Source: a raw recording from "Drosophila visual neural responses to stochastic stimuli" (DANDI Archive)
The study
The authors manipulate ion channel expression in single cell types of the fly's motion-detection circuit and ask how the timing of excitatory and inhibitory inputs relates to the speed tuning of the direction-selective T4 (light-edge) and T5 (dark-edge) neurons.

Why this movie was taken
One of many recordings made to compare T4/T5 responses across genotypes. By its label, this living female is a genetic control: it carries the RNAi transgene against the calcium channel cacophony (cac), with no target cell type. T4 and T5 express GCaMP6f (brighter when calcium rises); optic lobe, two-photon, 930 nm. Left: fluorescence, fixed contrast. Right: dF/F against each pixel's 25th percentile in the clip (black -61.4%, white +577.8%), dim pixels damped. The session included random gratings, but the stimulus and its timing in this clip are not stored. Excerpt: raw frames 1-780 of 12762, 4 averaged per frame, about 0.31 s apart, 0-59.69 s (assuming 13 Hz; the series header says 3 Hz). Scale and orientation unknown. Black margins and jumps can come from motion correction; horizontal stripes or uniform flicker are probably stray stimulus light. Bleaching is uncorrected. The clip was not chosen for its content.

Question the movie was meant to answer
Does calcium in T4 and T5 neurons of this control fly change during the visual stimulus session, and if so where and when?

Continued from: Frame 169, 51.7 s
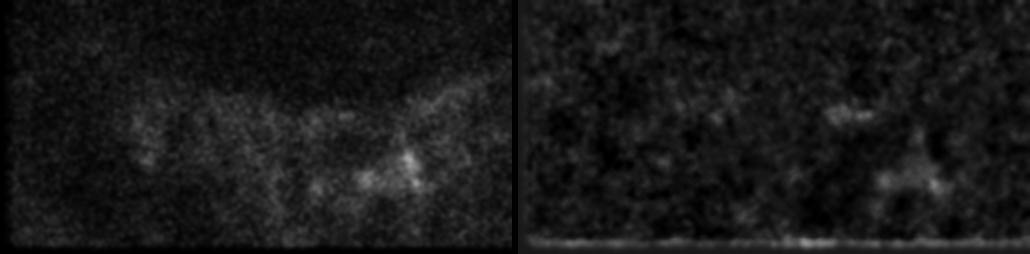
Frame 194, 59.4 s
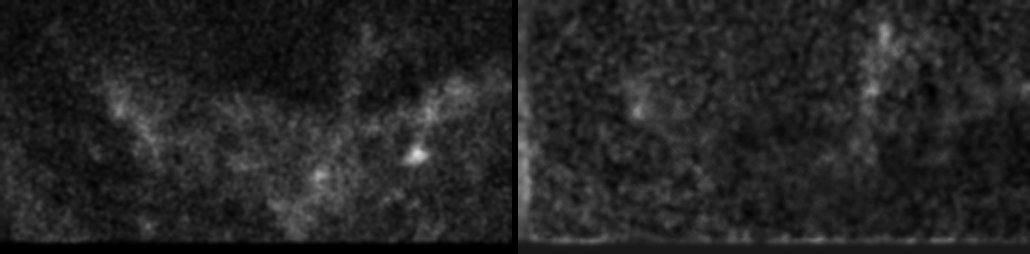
The T4/T5 neurites stay near baseline for about five seconds, then brighten in two places as the clip nears its end. The focus facing the dark gap is gone by 52.9 s. The compact spot regains its shape with the spot-side arm, and both fade again near 53.8–54.2 s as the tissue shifts, so the arm still follows the brain's movement.

From about 57.5 s the opposite arm gains dF/F in its outer part, with a clear focus by 57.8 s, and it is raised at 59.4 s. A strand across the dark gap also strengthens from about 58 s, reaching toward the central base by 59.4 s. The dim background rises over the same seconds, and other flies brighten at about the same time, so a stimulus has probably resumed. The strand lies where the process lit up at 8.6–9.8 s, and background light has risen at intervals of about 24–25 s, which suggests a repeating stimulus recruiting the same neurites.

Movement remains a rival: the brain shifts at 58.5–59.1 s, when the outer focus broadens into a patch, and the spot flattens while the spot-side arm becomes thinner and lumpier. Low baselines in the gap also exaggerate small gains.

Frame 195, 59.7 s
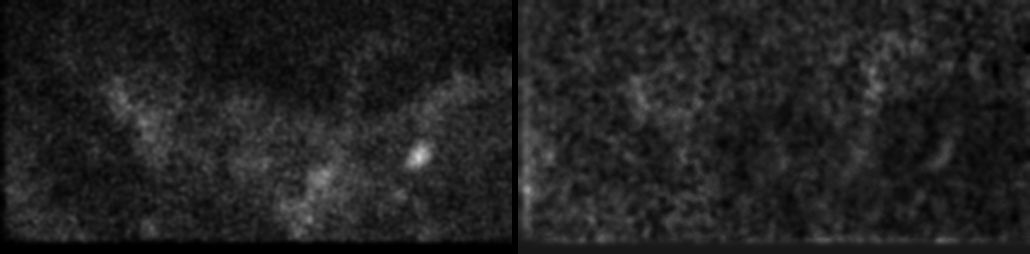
The T4/T5 neurites end the clip with both late rises weakening, but the brain shifts again, so this is not the steady-layout decay needed to confirm a response. The strand across the dark gap loses its strong outer dF/F focus within 0.3 s and breaks into weak patches, while the opposite arm's focus softens although the arm keeps its rough outline. GCaMP6f releasing calcium could contribute, most plausibly in that arm.

Meanwhile the compact spot becomes rounder and loses its link to the spot-side arm. A thin dF/F crescent on its outer flank probably reflects a small displacement rather than calcium entry. The abrupt change in the strand may therefore be partly a change of focus.

Over the minute, the strongest evidence for T4/T5 activity is the set of ordered spreads along the two arms: outward through the opposite arm at 8.6–12.0, 33.5–35.4 and 45.8–47.4 s, and in the reverse order at 24–25.5 s, followed by the sustained spot-side response at 27–30 s. Similar timing in other flies makes a shared stimulus likely, but which edge or direction drove each response is not recorded.

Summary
T4 and T5 neurons compute motion direction by combining excitation and inhibition from neighbouring visual points with different delays; depolarization admits calcium, which GCaMP6f reports. From other work, their terminals form retinotopic, direction-sorted layers [PMC5582866], so effective motion should recruit neurite groups in order. Here the labelled neurites rested near baseline at about 1.2–8, 31.5–33 and 52–57 s. Between these rests, dF/F rose in ordered spreads. It ran from the spot-side arm through the central neurites to the outer opposite arm at 8.6–12.0, 33.5–35.4 and 45.8–47.4 s, and in the reverse order at 24–25.5 s. The spot-side arm then stayed active, peaking near 28.6 s and fading by 32.6 s. The central neurites and base were strongly raised at 12.6 s and declined over several seconds, with a time constant near 2.5 s. The brain also moved, clearly near 10, 12–13, 18.5, 34.5, 47.7 and 51.7 s and repeatedly after 53 s, so details such as the broad arm at 12.9 s are mainly changes of focus. The compact spot stayed recognizable through most of each spread, so movement alone does not explain them.

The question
Yes: calcium very probably changed in T4/T5 neurites, at the places and times above. The largest event was at 46–47 s, when the spot-side arm and central neurites reached about six to seven times their earlier level above background. A smaller focus at 49.8–51.1 s and the rises from 57.5 s are weaker candidates because movement overlaps them. The stimulus is not stored, but dim background brightened and darkened on nearly the same schedule in five other flies of several genotypes, repeating about every 24–25 s. Tissue responses also clustered near 8–13, 24–26, 33–36 and 46–48 s in several of them. A shared stimulus is therefore likely; the background itself is probably stray stimulus light or out-of-focus fluorescence. No rise can be assigned to T4 rather than T5 or to a known direction, and this clip alone cannot show whether the control responds normally.

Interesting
1. The spread reversed: it ran inward from the opposite arm at 24–25.5 s but outward at 8.6–12, 33.5–35.4 and 46–47.4 s. Edges moving in different directions across a retinotopic map would do this. I am fairly confident of the order, but not of the stimulus. Test by aligning the stimulus log and mapping receptive fields along both arms.

2. The compact spot was often the brightest structure and changed more slowly than the arms. It rose to about 140% dF/F at 25.2 s, then declined while the neighbouring arm was still climbing. It may be a cell body or neurite bundle that integrates activity, or dense indicator shifting in focus. Confidence is low about its identity. Test with a high-resolution stack, a nuclear marker and a calcium-insensitive red reference.

3. Brain movement often accompanied the responses, near 10–13, 34.5 and 47–48 s, and images of some other flies also jumped near 10–13 s. The stimulus may trigger movement as well as visual activity, and in other flies behavioural state is linked to changed visual responses [PMC3810598]. Confidence is low, since movement also occurred at rest. Test by filming the legs and proboscis alongside a red reference, with the fly in darkness and during motion.

